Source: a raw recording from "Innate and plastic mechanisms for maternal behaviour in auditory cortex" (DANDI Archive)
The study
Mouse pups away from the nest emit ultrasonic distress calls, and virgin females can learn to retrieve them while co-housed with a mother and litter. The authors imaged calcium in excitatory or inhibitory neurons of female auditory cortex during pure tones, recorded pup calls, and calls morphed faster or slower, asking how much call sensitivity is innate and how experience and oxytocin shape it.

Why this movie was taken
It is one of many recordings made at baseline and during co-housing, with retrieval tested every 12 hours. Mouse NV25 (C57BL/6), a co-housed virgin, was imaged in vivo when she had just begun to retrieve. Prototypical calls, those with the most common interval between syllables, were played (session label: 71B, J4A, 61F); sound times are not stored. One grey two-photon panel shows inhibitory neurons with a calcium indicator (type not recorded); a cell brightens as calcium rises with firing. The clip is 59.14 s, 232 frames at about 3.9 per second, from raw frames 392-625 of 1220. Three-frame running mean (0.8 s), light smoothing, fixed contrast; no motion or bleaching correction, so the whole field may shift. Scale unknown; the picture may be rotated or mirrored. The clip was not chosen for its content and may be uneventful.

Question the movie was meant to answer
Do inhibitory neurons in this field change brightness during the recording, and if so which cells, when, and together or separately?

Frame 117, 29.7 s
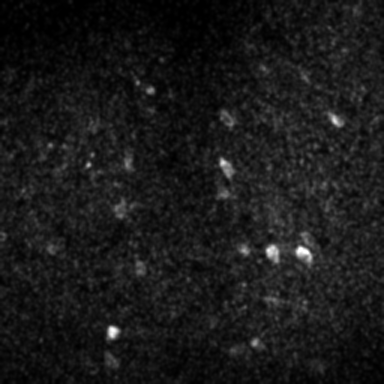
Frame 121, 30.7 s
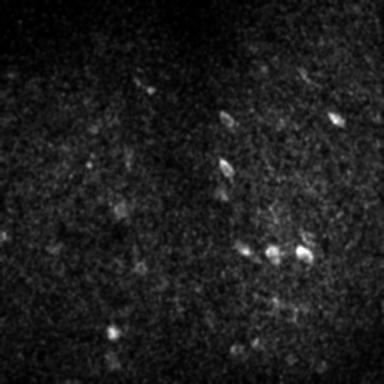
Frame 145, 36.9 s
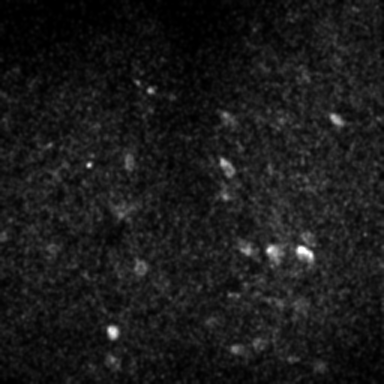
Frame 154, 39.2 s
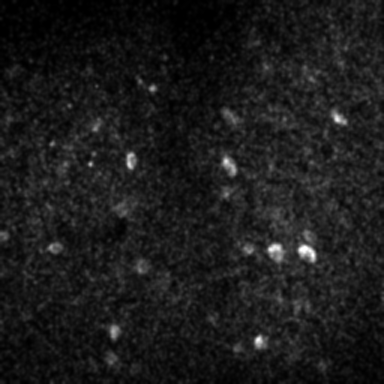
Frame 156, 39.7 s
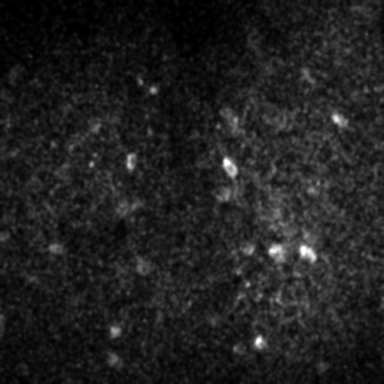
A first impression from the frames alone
One interneuron is repeatedly dim when the rest of the network is recruited. Seen: this soma is often bright in the first 28 s. It is dim or ring-like during the shared neuropil rises near 31, 35.8, 40.5, 42.2-43 and 58.6-59.1 s. It is compact and bright in the gaps, near 33.8, 38.5 and 46.6-48.6 s. The opposition appears only once shared events begin. Established: cortical interneuron classes inhibit one another, for example VIP cells inhibit somatostatin cells. Inference: this may be a cell suppressed by the drive that recruits its neighbours, so a field average would hide its response. The main rival is a small depth change accompanying each event, because the cell's outline changes from body to ring.

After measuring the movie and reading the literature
One flickering inhibitory cell loosely opposes its neighbours
One inhibitory neuron in a mouse's auditory cortex switches between bright and dim; it was dim at the peak of only 2 of 5 shared brightenings of the surrounding tissue, and 5 of its 9 dim spells came without a shared brightening, so suppression by its neighbours is not shown.

What fails comes first. The decisive tests, namely all 1220 raw frames, sound times, a z-stack, movement and cell class, cannot be run here. Those that could be run do not support suppression by a shared drive. With five shared neuropil rises in the clip, the cell is dim at the peak of two and dim at some time within four; under a stricter threshold it is three of four at the peak, under a looser one two of ten. Five of its nine dip epochs come without a shared rise, including two full-depth dips before 7 s. At the largest peak, 39.9 s, it is still bright, and the dip near 30 s begins about 0.8-1 s before the neuropil.

What is seen: a small round soma that swings between about 220-280 and 850-1160 units. The reader's dim times hold in the pixels, except that 35.8 and 40.5 s are intermediate values on falling flanks. Correlation with row neuropil is 0.00 before 28 s and -0.34 after (p = 0.14); over the clip -0.41 (p = 0.012-0.018). The relation to the faint neuron, -0.55 after 28 s, falls to p = 0.06-0.12 when corrected for 20 partners.

What counts against my own reading of an independently fluctuating cell: low frames rise from 10% to 30% after 28 s (p = 0.056), the high-passed correlation after 28 s is -0.37 (p = 0.029), and motion does not remove the relation (-0.37). It does weaken to -0.19 without 40.2-44 s.

Depth change is disfavoured but not excluded. Dim images are scaled copies of the bright soma (0.23-0.37) that blur does not improve, the profile is constant, and neuropil texture barely follows the cell after 28 s (r = 0.10). But that texture measure is insensitive to 3 px of blur and has no z calibration. The running mean, gamma and saturation cannot make these dips; excerpting may make the opposition look more consistent than it is.

Across six movies, which cover four fields, two of 106 cell-recordings are negative to neuropil, as chance gives, against 33 positive; one is the focal cell and the other is drift.

I favour (about 55%) a cell with its own irregular changes, partly overlapping an active epoch; state-linked or lateral suppression is about 28%. Inhibitory cells less active in active states are known in V1 (PMC5946730; also), and effects in auditory cortex are mixed. Nothing here is established as new. The source paper could not be opened; only its record was read.

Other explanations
1. State- or network-linked suppression: about 28%. For: 4 of 5 events contain a low frame; motion-partial r with the faint neuron -0.47. Against: 2 of 5 low at the peak; 5 of 9 dips without a rise; r weakens to -0.19 when 40.2-44 s is left out; pair relation p = 0.06-0.12 after correction. Needed and impossible here: running or pupil, cell class, full recording.
2. Sound-locked response differing in latency from the neuropil: about 10%. Correlation is most negative at +0.5 s (-0.39) and +0.49 at +4 s. Needed and impossible: sound times.
3. Depth or focus change: about 7%. Against: dips at 2, 6, 30-32 and 37 s with stable registration; unchanged footprint under scaling; neuropil texture r across windows is 0.81-0.89-like (mean 0.87, sd 0.02) and barely follows the soma after 28 s (r = 0.10; 0.29 over the clip). For or unresolved: the field shifts about 4 px after 37 s, texture is slightly lower after 38 s (0.859 vs 0.884), lowest at 39.9 s, and the positive control shows this test is sensitive to 2 px lateral shift (0.79) but hardly to 3 px blur (0.87); no z-stack exists to calibrate it. A small axial change is therefore disfavoured, not excluded.
4. Bleaching, saturation, over-subtraction: rejected. Full recovery at 46-49 s; saturated pixels only compress bright states; uncorrected r = -0.36.

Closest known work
Nearest: PMC5946730 (Dipoppa 2018; passages opened): in V1, 36% of superficial Pvalb cells correlate negatively with running and Sst cells mildly so in darkness. Same: single inhibitory neurons whose calcium falls in the active state. Differs: V1, known class, running measured, hundreds of cells. Nothing established here is new beyond it; only the setting (auditory cortex, first retrieval) differs.
PMC9279161 (Bugeon 2022; passages opened): V1 inhibitory subtypes differ in state modulation along a transcriptomic axis.
PMC8058405 (2021; passages opened): auditory cortex, VIP activation raised spontaneous firing in 44% and lowered it in 27% of neurons; running effects diverse. Same area; electrophysiology.
PMC6751373 (Bigelow 2019; passages opened): auditory cortex; VIP cells described as suppressing other interneurons; heterogeneous movement effects.
PMC8387235 (2021; passages opened): co-housed virgins, auditory cortex units and photometry; no such cell in the passages read.
PMC7591255 (abstract excerpt only): VIP and SST inhibit each other in V1.

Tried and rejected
Depth change: disfavoured by profile, template fit and texture, without a z calibration. Lateral motion: motion-partial r with neuropil after 28 s stays -0.37. A general push-pull motif: 2 of 106 cell-recordings. Baseline candidate x172,y236: slow drift. Opposition to the lower-left bright soma (r = 0.00 after 28 s) and to the companion soma (-0.08; motion-partial -0.42, inconsistent). Selection of the faint neuron as partner: corrected p = 0.06-0.12. Withdrawn from my first draft: 'rhythm', 'about 106 cells', and depth at 2%. Processing: the three-frame mean can shift onsets by about 0.26 s but cannot make several-second dips; gamma was inverted; the clip is 232 of 1220 raw frames, so whether the opposition outlasts it is unknown.

